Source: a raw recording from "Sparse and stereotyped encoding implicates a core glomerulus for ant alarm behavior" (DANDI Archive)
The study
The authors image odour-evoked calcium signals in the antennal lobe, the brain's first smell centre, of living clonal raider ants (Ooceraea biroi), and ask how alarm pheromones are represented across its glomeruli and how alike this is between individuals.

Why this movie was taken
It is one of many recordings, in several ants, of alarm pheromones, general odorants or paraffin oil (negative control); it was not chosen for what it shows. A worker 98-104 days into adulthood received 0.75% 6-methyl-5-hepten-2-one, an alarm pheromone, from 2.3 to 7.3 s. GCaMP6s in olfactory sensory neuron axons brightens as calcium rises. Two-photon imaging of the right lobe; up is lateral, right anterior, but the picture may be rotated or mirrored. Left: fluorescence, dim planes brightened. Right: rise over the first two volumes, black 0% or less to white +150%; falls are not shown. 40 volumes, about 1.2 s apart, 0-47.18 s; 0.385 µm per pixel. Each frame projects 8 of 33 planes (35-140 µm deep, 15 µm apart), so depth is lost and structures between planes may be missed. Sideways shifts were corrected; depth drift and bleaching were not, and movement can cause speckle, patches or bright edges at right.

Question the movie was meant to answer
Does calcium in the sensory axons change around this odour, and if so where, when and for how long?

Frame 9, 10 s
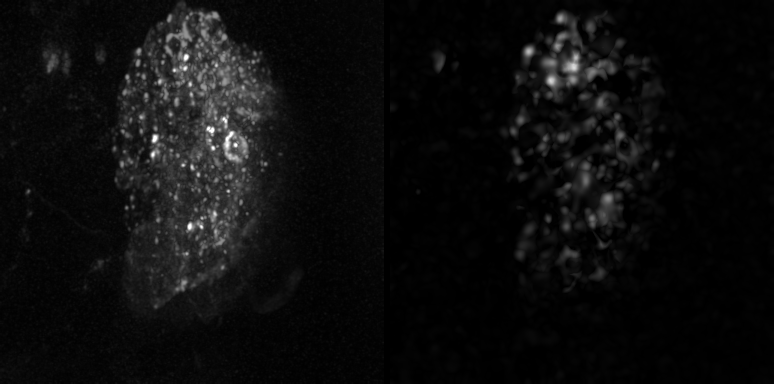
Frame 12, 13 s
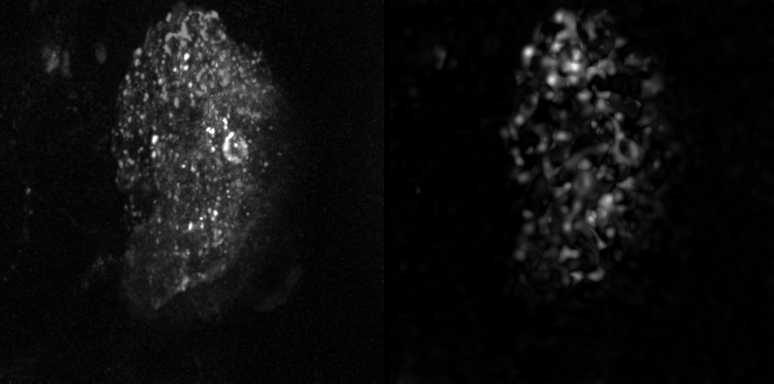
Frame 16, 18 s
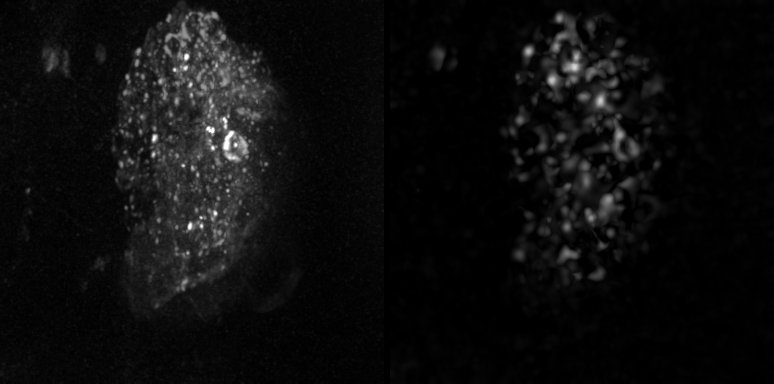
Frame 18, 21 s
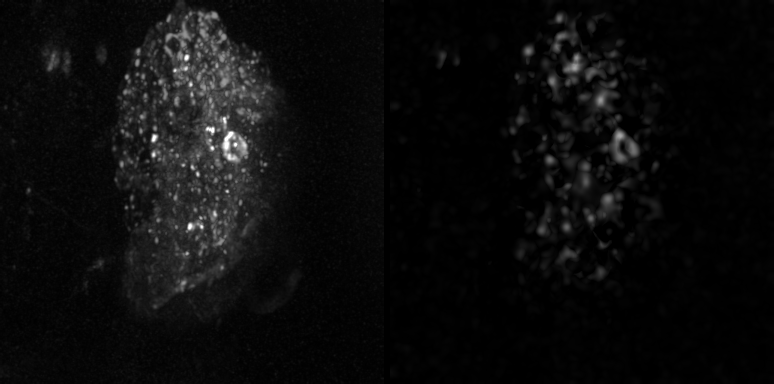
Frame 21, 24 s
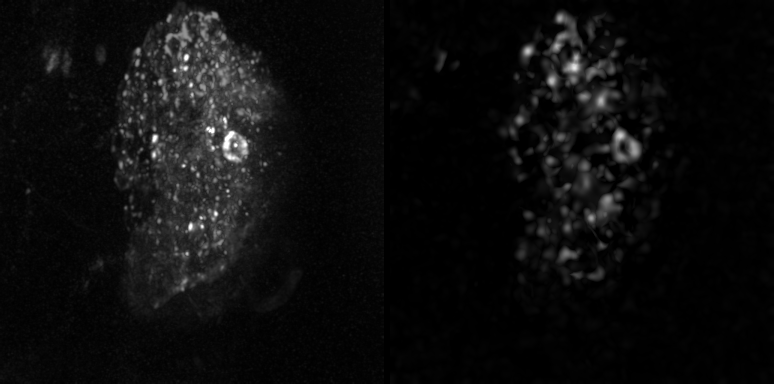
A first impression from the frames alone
One glomerulus-like ring ramps up after the odour ends and stays bright to the end. Seen: the ring is faint at 0-1 s and sharper from 2 s, but does not stand out in the rise map during the odour. From about 8-10 s its rim brightens in place, climbs for roughly 15-20 s and is still raised at 47 s, while the tissue around it flickers up and down. At 21 s it is the clearest raised structure in the lobe. Established: GCaMP6s normally rises within about a second of strong firing and decays within seconds, so a late ramp outlasting a 5 s odour is unusual. Inference: sustained or after-firing of one receptor channel, odour retained on the antenna, slow calcium clearance, slow release from local inhibition at the terminals, or neuromodulation. The notes say it recurs with this odour in this ant and at a matching place in other ants, but not with 4-methyl-3-heptanol in this ant, which argues against depth alone. The sharpening at 2 s could also hide an early component beneath the movement.

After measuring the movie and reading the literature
One smell-centre ring slowly lights up and stays bright
In four of four recordings, from what appear to be two ants, a ring in the smell centre began to brighten around the end of a five-second puff of one alarm scent and was still bright when recording stopped, whereas in the one recording of a related scent in one of these ants it did not climb.

What could not be tested comes first: there was no paraffin oil, no no-odour run, no second dose and no measure of odour clearance, so neither odour causation nor mechanism is shown.

What is seen is solid. A ring about 11 µm across, consistent with one glomerulus, climbs slowly after a five-second pulse of 0.75% 6-methyl-5-hepten-2-one. In the main movie ring over surround rises from about 1.16 during the odour to about 2.0, half-way at 12 s and 90% at 24 s, with 92% of the gain left at 47 s. Part of this is the surround dimming; the ring itself gains 1.42-fold from odour window to late frames.

A slow rise occurs in 4 of 4 recordings of this odour. They probably come from two ants, not three: the two recordings from outside the main ant share fine texture (r 0.53, against at most 0.23 between different ants). In the main ant the ring does not climb in the one recording of 4-methyl-3-heptanol.

The picture merges 8 of 33 planes, each brightened differently, so depth movement or a switch between planes could mimic a change. I therefore compared early and late frames with matching surroundings, and did the same for 81-124 other disks per movie. The ring exceeds all of them at three late periods in 3 of 4 recordings (for example 1.52, 1.62 and 1.65 in the main movie), and is 0.90-0.95 in the control. The fourth recording is noisy: one other disk does as well. Matching also worsens late in the movies, and without the original planes a small projection effect remains possible.

Other measurements cut against the first reading. The sharpening at 2 s coincides with movement, and a similar step occurs with 4-methyl-3-heptanol. Fitted onset is 5.9-7.7 s in the three clearer recordings, straddling the odour's end at 7.3 s, and the laboratory's later Methods show that late responses are expected in this set-up. Persistence is not unique: a spot in an ant given 12% 4-methyl-3-heptanone also stays bright, though it rises sooner. Unmatched late events occur elsewhere in both main-ant recordings.

Lingering dilute odour (about 45%) and sustained firing or slow terminal calcium (about 30%) both fit. The nearest phenomenon I opened is prolonged and off responses in fly sensory axons (PMC5960692). What is left as new is a slow climb in one ring after an alarm pheromone, in about two ants. The source paper could not be opened and may already plot it.

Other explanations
1. Depth drift, focus or plane-to-plane switching in the projection (~7%): for, frequent movement, a f3 step also seen with the other odour, weaker matching late; against, depth-matched ring gain above all 81-116 null disks in 3 of 4 recordings at all three times, and below 1 in the control.
2. Bleaching or display (~1%): surround falls, ring rises, fixed contrast within a movie.
3. Light-driven or spontaneous ramp (~8%): against, absent with 4-methyl-3-heptanol in the same ant (one recording only), similar onset in 3 of 4. For, unlocked late events exist: sites at (138,153) in main after ~33 s and (182,218) in the repeat after ~24 s. Paraffin oil not seen.
4. Odour lingering in tubing, chamber or antenna (~45%): explains slow rise and no decay; a 12% 4-methyl-3-heptanone spot also stays bright to 47 s. Against, that spot rises from ~3.6 s and half-rises by 6 s, but it is another odour, 16-fold dose, another ant.
5. Sustained receptor firing or slow calcium clearance (~30%): fits; not tested.
6. Off response/release from inhibition (~6%): onset straddles odour end; set-up latency weakens it.
7. Neuromodulation (~3%): no positive evidence.

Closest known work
Nearest opened for the phenomenon: PMC5960692 (Lüdke et al. 2018, Drosophila; passages read). Same: on, off and prolonged odour-evoked calcium in sensory-axon glomeruli, outlasting a 10 s odour. Differs: fly, other odours; what is left here is a slow climb in one ring after an alarm pheromone in ants.
Nearest opened for animal and rig: PMC11265976 (same group; passages read). Same: GCaMP6s in sensory axons, stereotyped alarm glomeruli, late analysis windows; one response (3-hexanone in PGb) declines more slowly in old ants. Differs: this odour is not in the imaging panel as described; no >40 s ramp in the passages read.
PMC10334690 (source paper): tried, not available; probably closest of all.
PMC2841603 (Camponotus calcium imaging): search result only, not opened.
PMC9941220 (clonal raider ant alarm pheromone): searched inside, no match for this odour name.

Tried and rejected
Three ants: rejected on check; two of the recordings look like the same ant. Strict 'after the odour ends': not upheld, fitted onset straddles 7.3 s. Depth drift: depth-matched pairs across the whole late period, with the same rule for null disks; ring exceeds all nulls in 3 of 4, not in rec_15993816. Unmatched late/odour ratio: ring 1.32 against null maximum 1.67 in rec_15993816. Bright dot inside the ring as a landmark: unusable, at ceiling in most frames. Early step at f3: set aside, also present with 4-methyl-3-heptanol. Other late sites: not matched across movies. Ring positions in the other ant were chosen by eye where it brightened, so that match is not blind. Source paper and preprint: not reachable.

